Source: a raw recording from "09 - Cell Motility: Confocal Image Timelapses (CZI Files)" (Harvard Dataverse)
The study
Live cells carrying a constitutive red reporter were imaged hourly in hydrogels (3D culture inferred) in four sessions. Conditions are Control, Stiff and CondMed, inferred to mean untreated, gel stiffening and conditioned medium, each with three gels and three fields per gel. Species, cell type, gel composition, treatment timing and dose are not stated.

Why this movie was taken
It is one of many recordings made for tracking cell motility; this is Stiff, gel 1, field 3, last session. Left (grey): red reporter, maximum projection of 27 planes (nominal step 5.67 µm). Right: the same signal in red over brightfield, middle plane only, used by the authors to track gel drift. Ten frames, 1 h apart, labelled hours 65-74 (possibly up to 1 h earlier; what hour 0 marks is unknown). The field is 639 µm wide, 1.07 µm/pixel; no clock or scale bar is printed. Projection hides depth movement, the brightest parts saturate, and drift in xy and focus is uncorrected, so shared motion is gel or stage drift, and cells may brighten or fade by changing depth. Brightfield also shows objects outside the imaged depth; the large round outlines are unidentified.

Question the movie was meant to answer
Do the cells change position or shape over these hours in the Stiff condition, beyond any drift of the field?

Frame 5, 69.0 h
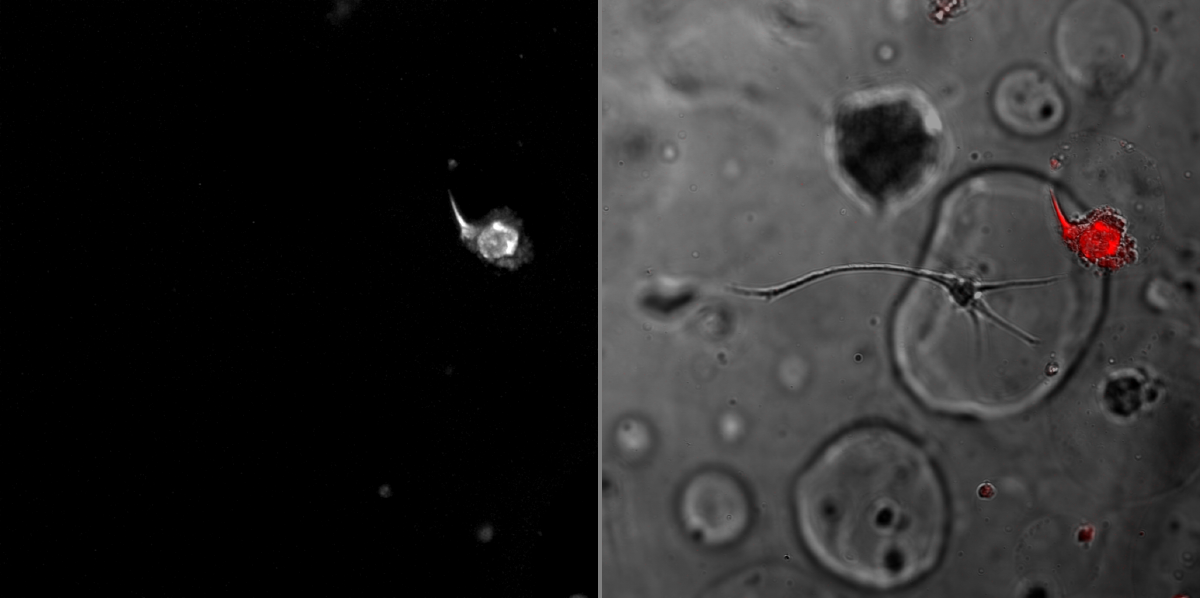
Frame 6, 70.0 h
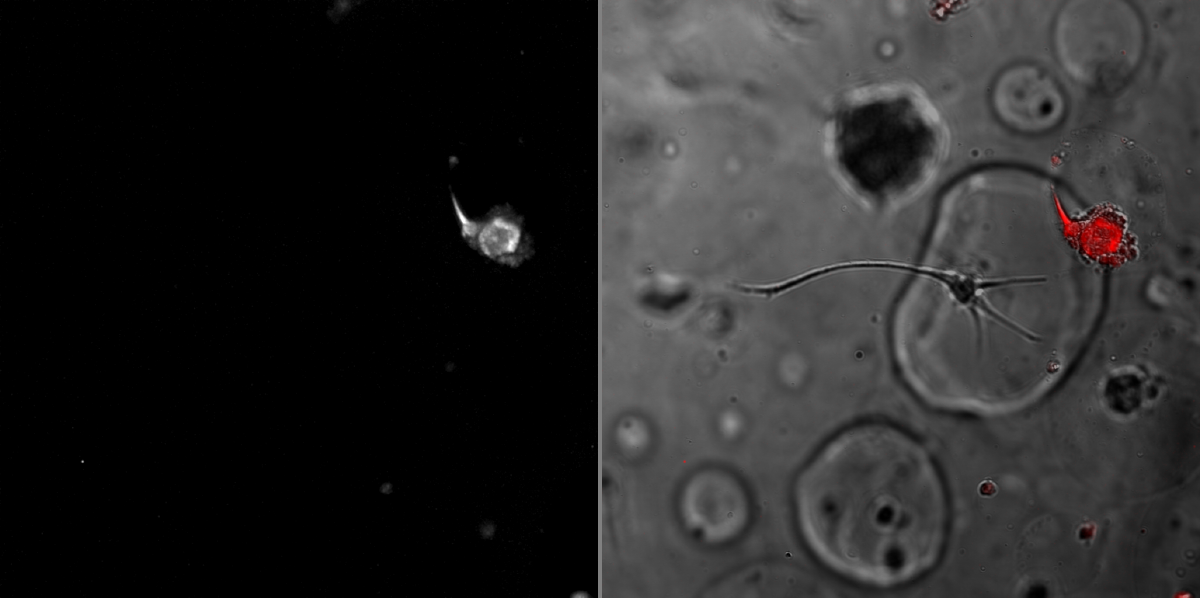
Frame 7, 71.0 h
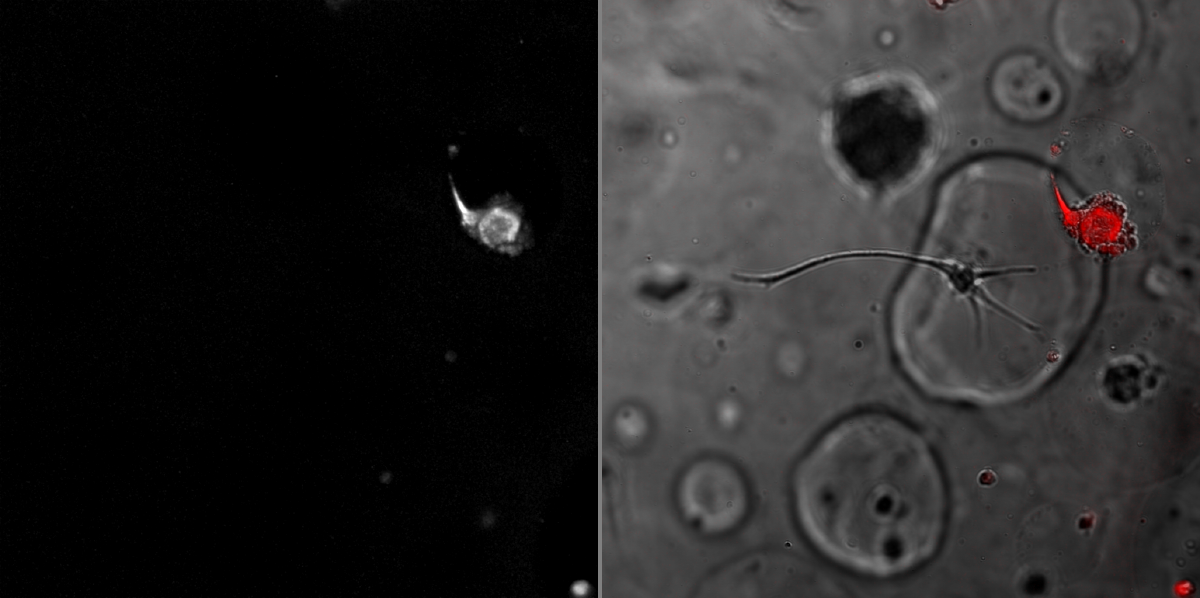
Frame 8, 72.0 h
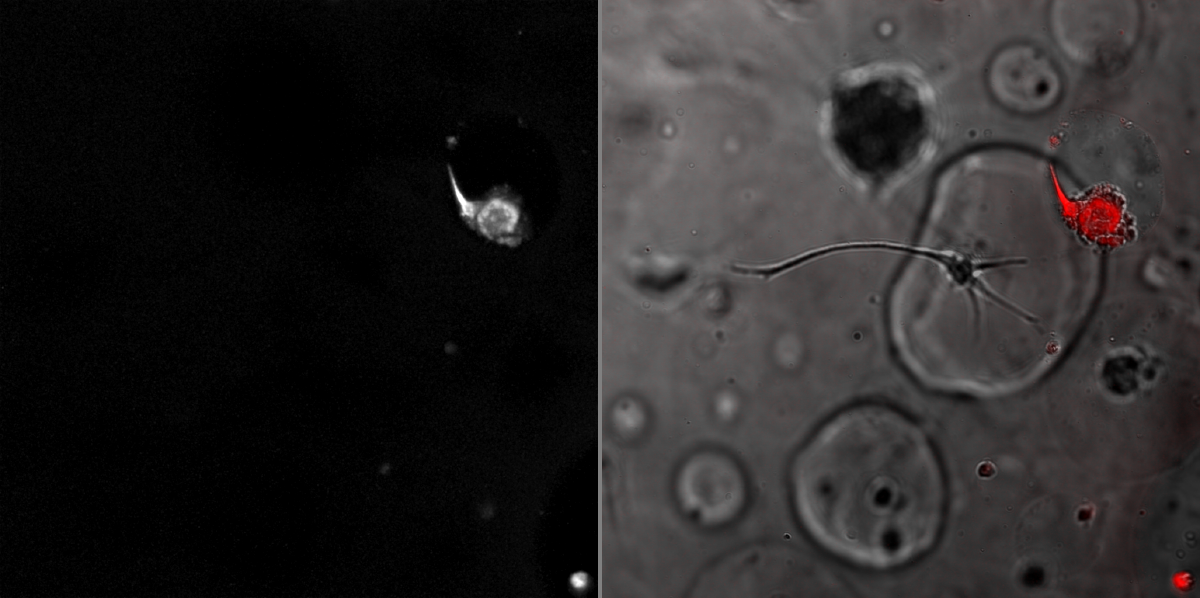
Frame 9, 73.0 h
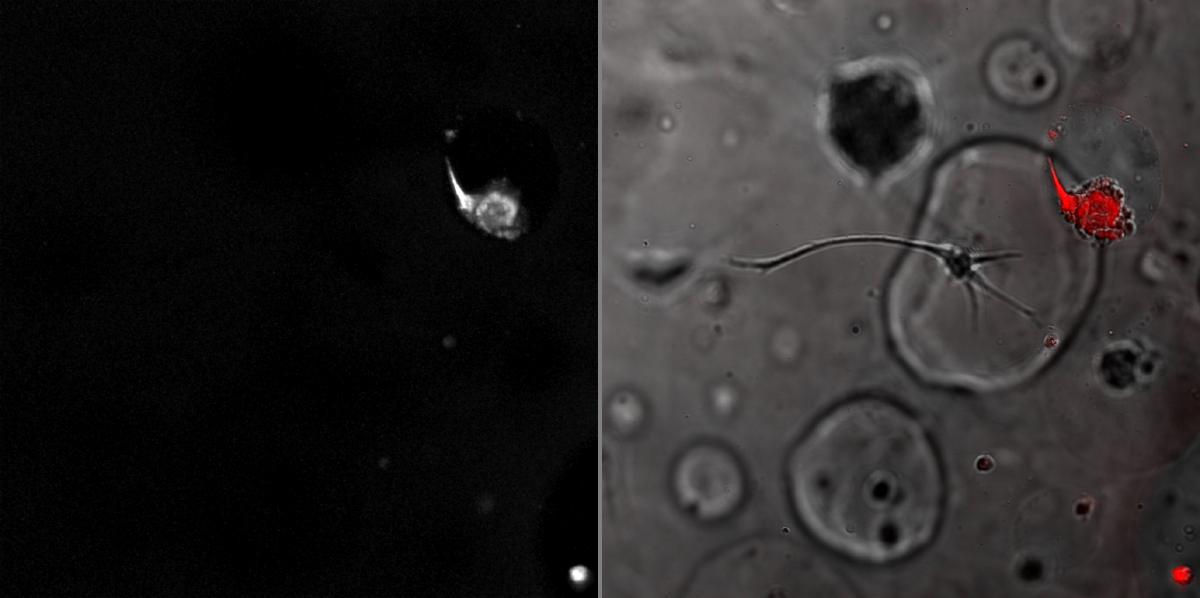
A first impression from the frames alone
One arm shortens steadily for about four hours, slows, then possibly regrows, while the sibling shafts and body hold. Seen: at 65-69 h this arm is long and tapered. From 70 h it is blunt-ended and shorter relative to the cell body in each frame to 73 h, with about 35 µm of shaft lost in total, then perhaps 5-7 µm longer at 74 h. The bead-facing shaft and the long process keep their reach. Inference: near-even loss of about 10 µm per hour looks like paced dismantling of the shaft (microtubules and adhesions) rather than elastic recoil, which is usually faster. A cell controlling each arm separately and stopping at a stub would be a clear case of reshaping without migration. Hourly sampling could hide jerks, and the regrowth is near the focus limit.

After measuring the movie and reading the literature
One arm of a cell withdraws, then regrows
In one gel-embedded cell with several long arms, one arm shortened by about 34 µm over four hours at a slowing pace and then lengthened by about 8 µm, in the single plane imaged, while two neighbouring arms kept their length.

What cannot be tested comes first: there is one brightfield plane, one frame per hour and no label for membrane, adhesions or cytoskeleton. The count is one arm of one cell.

Within that limit the observation holds. With the cell body held fixed, the end of the right-hand arm moves from 84.0 µm at 69 h to 50.3 µm at 73 h, then reads 58.3 µm at 74 h. The bead-facing arm stays at 77.0-79.7 µm and the long process at 62.1-65.3 µm by the same threshold. A looser threshold makes the long process unstable, and the short lower arm is too blurred to measure and might even lengthen, so 'the siblings hold' applies to two arms only.

The pace is not even: losses are 11.2, 10.7, 7.5 and 4.3 µm per hour. The first of these starts from a diffuse end at 69 h. Slowing over hours excludes one quick recoil, not short slips. The first reader's paced microtubule dismantling is untested, as are adhesion release and myosin pulling.

Could the arm have tilted out of plane? From 70 h its end is sharp, falling off within 2.1-3.2 µm; the shaft near it is no wider than mid-shaft until 72 h, and it does not swing sideways. That favours true shortening. At 73-74 h the end is fainter, so the regrowth is a little less sure. Other planes of the raw stack would decide.

Two faint specks remain on the vacated line. I had read them as material left at swellings seen earlier on the shaft. A chance test does not support this: such a match arises 5-21% of the time in the two frames that match, and earlier frames do not match. A strict filter loses the specks by 73 h. They may be cell remnants or debris.

In none of five other movies did I find a clear stepwise withdrawal. One, Stiff gel 3 field 3, has a process that thins or withdraws beside a fixed fluorescent bead and is partly refilled; one control movie has an arm lost within an hour; three have nothing clear by eye. No tie to stiffening can be made.

The record does not mention the behaviour and no source paper was found. Fibroblasts in collagen are known to retract and then re-extend protrusions, and dendritic cells retract single arms through local microtubule loss. What is left as new is one slow time course, in a cell whose body does not move.

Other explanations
1. Arm tilts out of the plane at full length (about 12%). For: single plane, focus drifts, end fainter at f9-f10. Against: sharp, unbroadened end and steady line. Decisive test, raw brightfield stacks, not available.
2. Gel or focus drift alone (under 3%). Against: bead-facing arm holds within 2.7 µm and long process within 3.2 µm at half contrast. The out-of-focus lower arm cannot help.
3. Distal shaft fragments rather than being drawn in (about 15%, may combine). For: specks that fade. Against: too small for 34 µm of shaft; stepwise recession.
4. Specks are debris or gel features (about 50%, affects only the remnant claim). For: chance-level match to swellings, faintness. Against: they lie on the old track and exceed parallel background lines.
5. Dying cell (about 10%). For: no visible red, dark body. Against: two arms hold, one re-extends.
6. Paced microtubule dismantling (first reader): untested; the pace is slowing, not even, and rate does not separate mechanisms.

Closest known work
Nearest: PMC3531413 (opened in passages): contractile fibroblasts in 3D collagen retract and extend individual protrusions over 30 minutes, unstretched controls included; retraction followed by reinforcement was frequent. Same: reversible protrusion retraction in 3D. Differs: stretch experiment, shorter time. Left as new: only the hours-long, slowing time course of one arm in a cell with a still body.
PMC7265309 (opened in passages): dendritic cells retract individual protrusions when microtubules there depolymerise, through RhoA and myosin. Same: one arm goes, others stay. Differs: migrating immune cells, mechanism tested.
PMC11081009 (opened in passages): retraction fibres with vesicle-like swellings are left by retracted protrusions. Same: possible remnants. Differs: commentary, no 3D arm data.
PMC3857815 (opened in passages): dermal fibroblasts in synthetic gels are multipolar and migrate by elongation and rear release. Differs: no body translocation here.
PMC9950420 (abstract only): swellings on retraction fibres; not tested here.

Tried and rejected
Even-pace retraction: rejected, steps fall from 11 to 4 µm. Drift as cause: rejected by the bead-facing arm. Specks placed at earlier swellings: dropped as evidence, chance match 5-21% and mismatches at f1-f3. 'All siblings hold': narrowed to two arms; lower arm unmeasurable. Lengths at f1-f3 not used (78.1, 71.7, 86.7 µm, focus-dependent). Strict speck filter: none at f9-f10. A check was an empty run.
Processing: the brightfield is one plane, not a projection, so projection and averaging cannot create the shortening, but taking one plane could if the arm tilted. Shrinking to 1.07 µm/pixel limits the specks. The other-movie bead is a maximum projection in red, so its depth is unknown.

